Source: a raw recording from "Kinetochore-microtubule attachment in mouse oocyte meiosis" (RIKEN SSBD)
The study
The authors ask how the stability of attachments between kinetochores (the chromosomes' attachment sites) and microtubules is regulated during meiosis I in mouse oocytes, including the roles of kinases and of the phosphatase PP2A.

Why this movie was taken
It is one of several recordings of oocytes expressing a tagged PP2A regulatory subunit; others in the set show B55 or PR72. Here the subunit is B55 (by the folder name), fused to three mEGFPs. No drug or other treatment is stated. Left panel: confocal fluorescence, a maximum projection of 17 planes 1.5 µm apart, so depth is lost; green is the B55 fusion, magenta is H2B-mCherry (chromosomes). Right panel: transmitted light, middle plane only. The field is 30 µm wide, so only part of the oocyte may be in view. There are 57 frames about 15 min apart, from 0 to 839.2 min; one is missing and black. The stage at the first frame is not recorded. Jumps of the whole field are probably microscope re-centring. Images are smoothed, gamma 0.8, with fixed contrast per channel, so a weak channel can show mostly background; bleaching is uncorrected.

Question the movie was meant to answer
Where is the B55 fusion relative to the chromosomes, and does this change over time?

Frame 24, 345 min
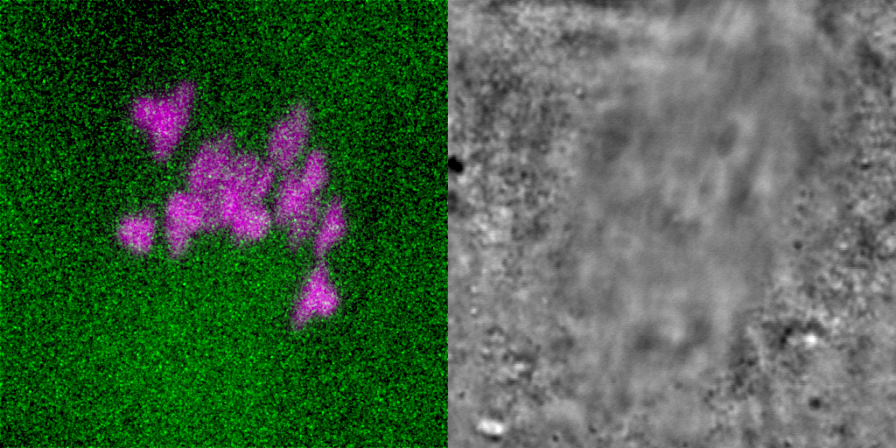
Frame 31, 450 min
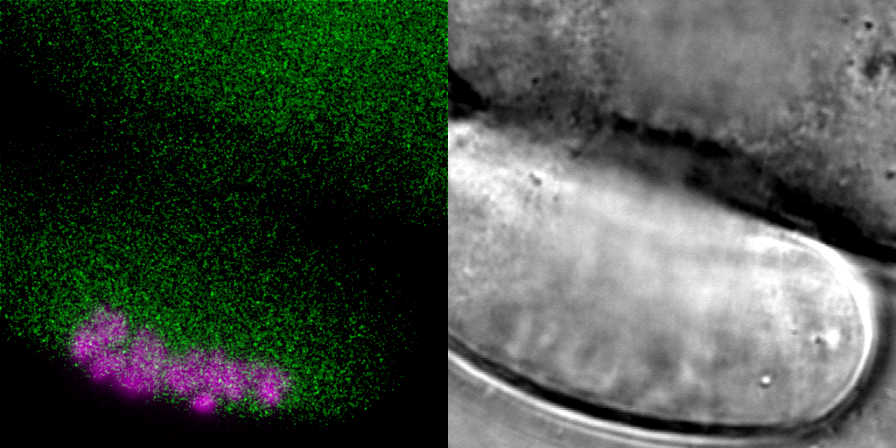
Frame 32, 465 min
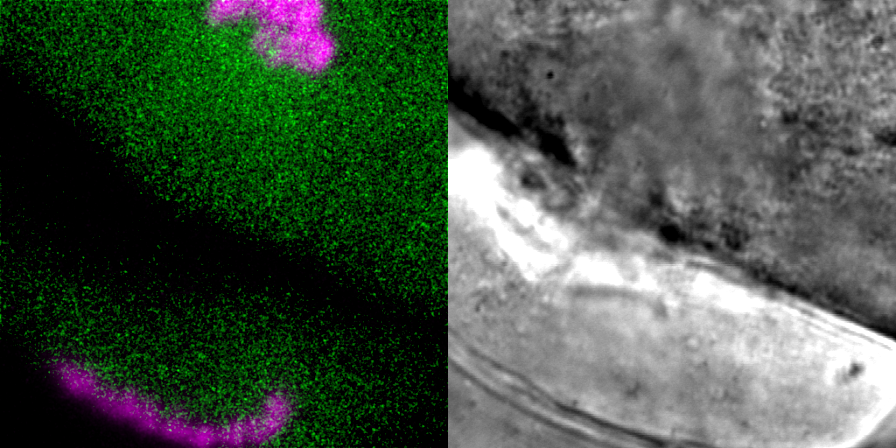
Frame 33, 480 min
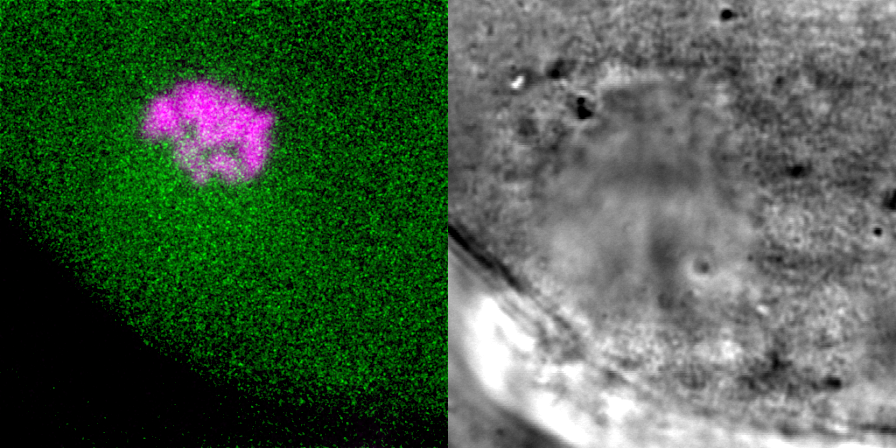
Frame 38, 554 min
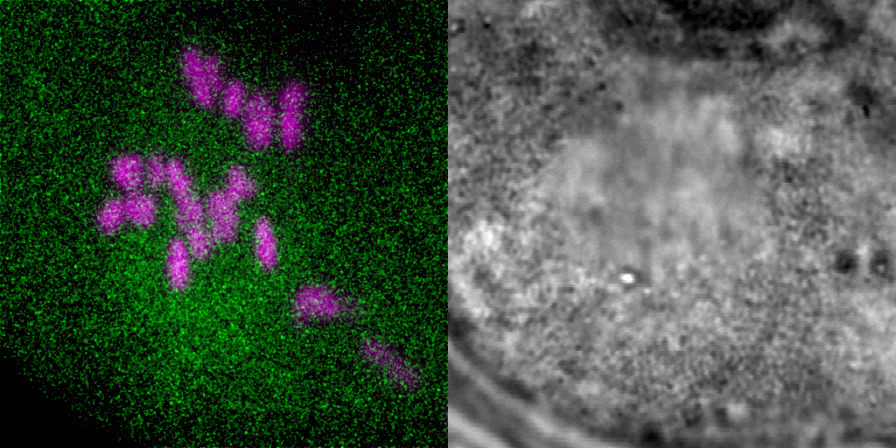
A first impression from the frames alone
B55 fusion builds a persistent one-sided region beside the chromosomes without marking them. Seen: from about 285 min the fusion is brighter on the cortical side of the chromosomes. The contrast grows before anaphase I (earlier notes: about 1.2 times the flanking cytoplasm at 285 min, 1.7 times at 405 min). It reappears next to the retained set at 465-480 min, when the droplet is out of view, and lasts through meiosis II, extending a little beyond the smooth zone. Inference: the fusion may weakly associate with spindle-pole material, membranes or ribosome-rich cytoplasm, or fill space that organelles vacate. A cytoplasmic store of this Cdk1-opposing phosphatase near the future division site would matter for local mitotic exit. The oil droplet dims the other half, and any fixed display floor would inflate the ratio as total signal falls.

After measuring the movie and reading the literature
One-sided B55 patch: real, cause unsettled
A bright patch of tagged B55 really does sit on one side of the chromosomes in one mouse oocyte, largely where granules are scarce, but other oocytes of the set do not repeat it cleanly, and an oil droplet explains its one-sidedness only in part.

What could not be settled comes first. There is no free 3×mEGFP control, no single-plane data and no droplet-free spindle seen side-on in meiosis I. One test of the droplet explanation came out against it in the main oocyte.

The patch is real. From about frame 20 the brightest B55 signal is a compact region on the cortical side of the chromosomes, 11-15 µm away in late meiosis I and mostly 5-10 µm in meiosis II. Contrast rises from 1.2 to 1.7 before anaphase I, and so does the plain difference (17 to 30), which a fixed display floor cannot inflate. Chromosomes are not marked.

Part of it looks ordinary. The spindle is a clearing in granular cytoplasm where a diffuse protein has more room. After anaphase I and in meiosis II the patch lies within this clearing. In oocyte L1 the fusion fills the whole spindle area as a disc, 1.2 to 1.9 times the surroundings in meiosis I, and its side-on plate is bright on both sides. Enrichment is thus clear in two of four B55 oocytes, weak and brief in L11, and reversed in L7 and in both PR72 oocytes. Weak expression may explain L7; this is untested.

The one-sidedness is seen in two of four, both with droplets close by. In L11 the brightest direction is opposite the droplet in 12 of 12 frames, and chromosomal mCherry is dimmed on the droplet side in all 12, which points to shading. The main oocyte is different. In meiosis II its droplet direction turns by about 60°, yet the patch stays in place, and mCherry is dimmed by only 1-8% against a roughly twofold difference in green. In L1 a droplet 10-14 µm away does not dim its side. In late meiosis I the main patch also peaks at or past the edge of the clearing. Droplet shading therefore cannot be the whole answer for the main oocyte.

The maximum projection of 17 planes could contribute: a pole tilted toward the objective would look brighter, and both flanks also brighten toward the cortex in late meiosis I. A real pole-side accumulation remains possible at about 18%. No phosphatase activity was measured, and the patch persists through meiosis II arrest, so a role in mitotic exit is not supported.

The nearest paper opened, PMC11222656, describes soluble proteins concentrating in the organelle-poor spindle of worm oocytes. Antibody staining in mouse oocytes found B55α diffuse after nuclear breakdown (PMC5432312). The source paper could not be opened. Free 3×mEGFP in droplet-free oocytes, side-on, in single planes, would decide.

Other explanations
1. True enrichment at the cortex-facing spindle pole or adjacent cytoplasm, about 20%. For: in main MII the patch keeps its place while the droplet direction turns (5 frames); late-MI peak is at 11-15 µm, past the smooth zone's edge; the difference grows. Against: 2 of 4 B55 oocytes at most; in L11 the direction follows the droplet; L1 is two-sided.
2. Depth, tilt and projection alone, about 20%. For: a pole tilted toward the objective looks brighter in a maximum projection; fixed floor; both late-MI flanks also rise toward the cortex. Against: compact shape rather than a plain gradient; the L1 disc.
3. Functional cortical store for mitotic exit, under 5%. Against: it persists through MII arrest; no activity is measured.
4. Oocyte-specific expression or local translation/injection effects, about 5%: not testable here.
L7 and PR72 show the opposite pattern. Organelle binding, or autofluorescence in weak expressers, is possible: noise variance/mean is 13.3 (L7) and 14.6 (PR72 L6) against 9.9-11.4 in the other B55 movies, only a modest difference.

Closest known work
Nearest opened: PMC11222656, C. elegans oocytes: soluble tubulin and a GFP tetramer concentrate in the spindle volume because organelles outside an ER envelope take up space. Same: diffuse protein enriched in an organelle-poor spindle zone. Differs: species, protein, not one-sided.
PMC5432312 (opened): B55α immunofluorescence in mouse oocytes, nuclear at GV, then throughout the cytoplasm with no specific accumulation after GVBD. Same: no chromosome marking. Differs: no spindle-zone accumulation; in our GV frames the live fusion is darker in the nucleus.
PMC7072534 (opened): review citing the source paper; nothing on B55 location in the passages read.
PMC6959240 (search abstract only): ER then mitochondria surround the mouse MI spindle.
PMC8370769 (search abstract only): PP2A-B55 reactivation at MI/MII in sea star; timing, not place.
Left as new: only a possible spindle-zone accumulation of exogenous B55 in mouse oocytes, clear in 2 of 4, and an unexplained one-sided patch in 1 oocyte.

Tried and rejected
Ratio inflation by a fixed floor as sole cause: rejected, the difference also grows. Noise: rejected, compact and consistently placed over more than 30 frames. Droplet shading as the full cause in main MII: not supported. Averaged-flank normalisation looked symmetric in MI (on/lateral about 1.3 on both sides at frames 22-26), but separate flanks did not: at frames 27-29 the on-axis signal is 0.7-0.9 of the non-droplet flank on the inner side and 1.2-1.4 on the cortical side; not used as proof. Main MI inside/surround (1.03-1.10) is weak and shaded. L11 frames 21-40 are near the floor, so ratios are unreliable. My first draft treated L1 as clear of its droplet; in late MII it is not (10-14 µm). Missing frame 49 excluded.

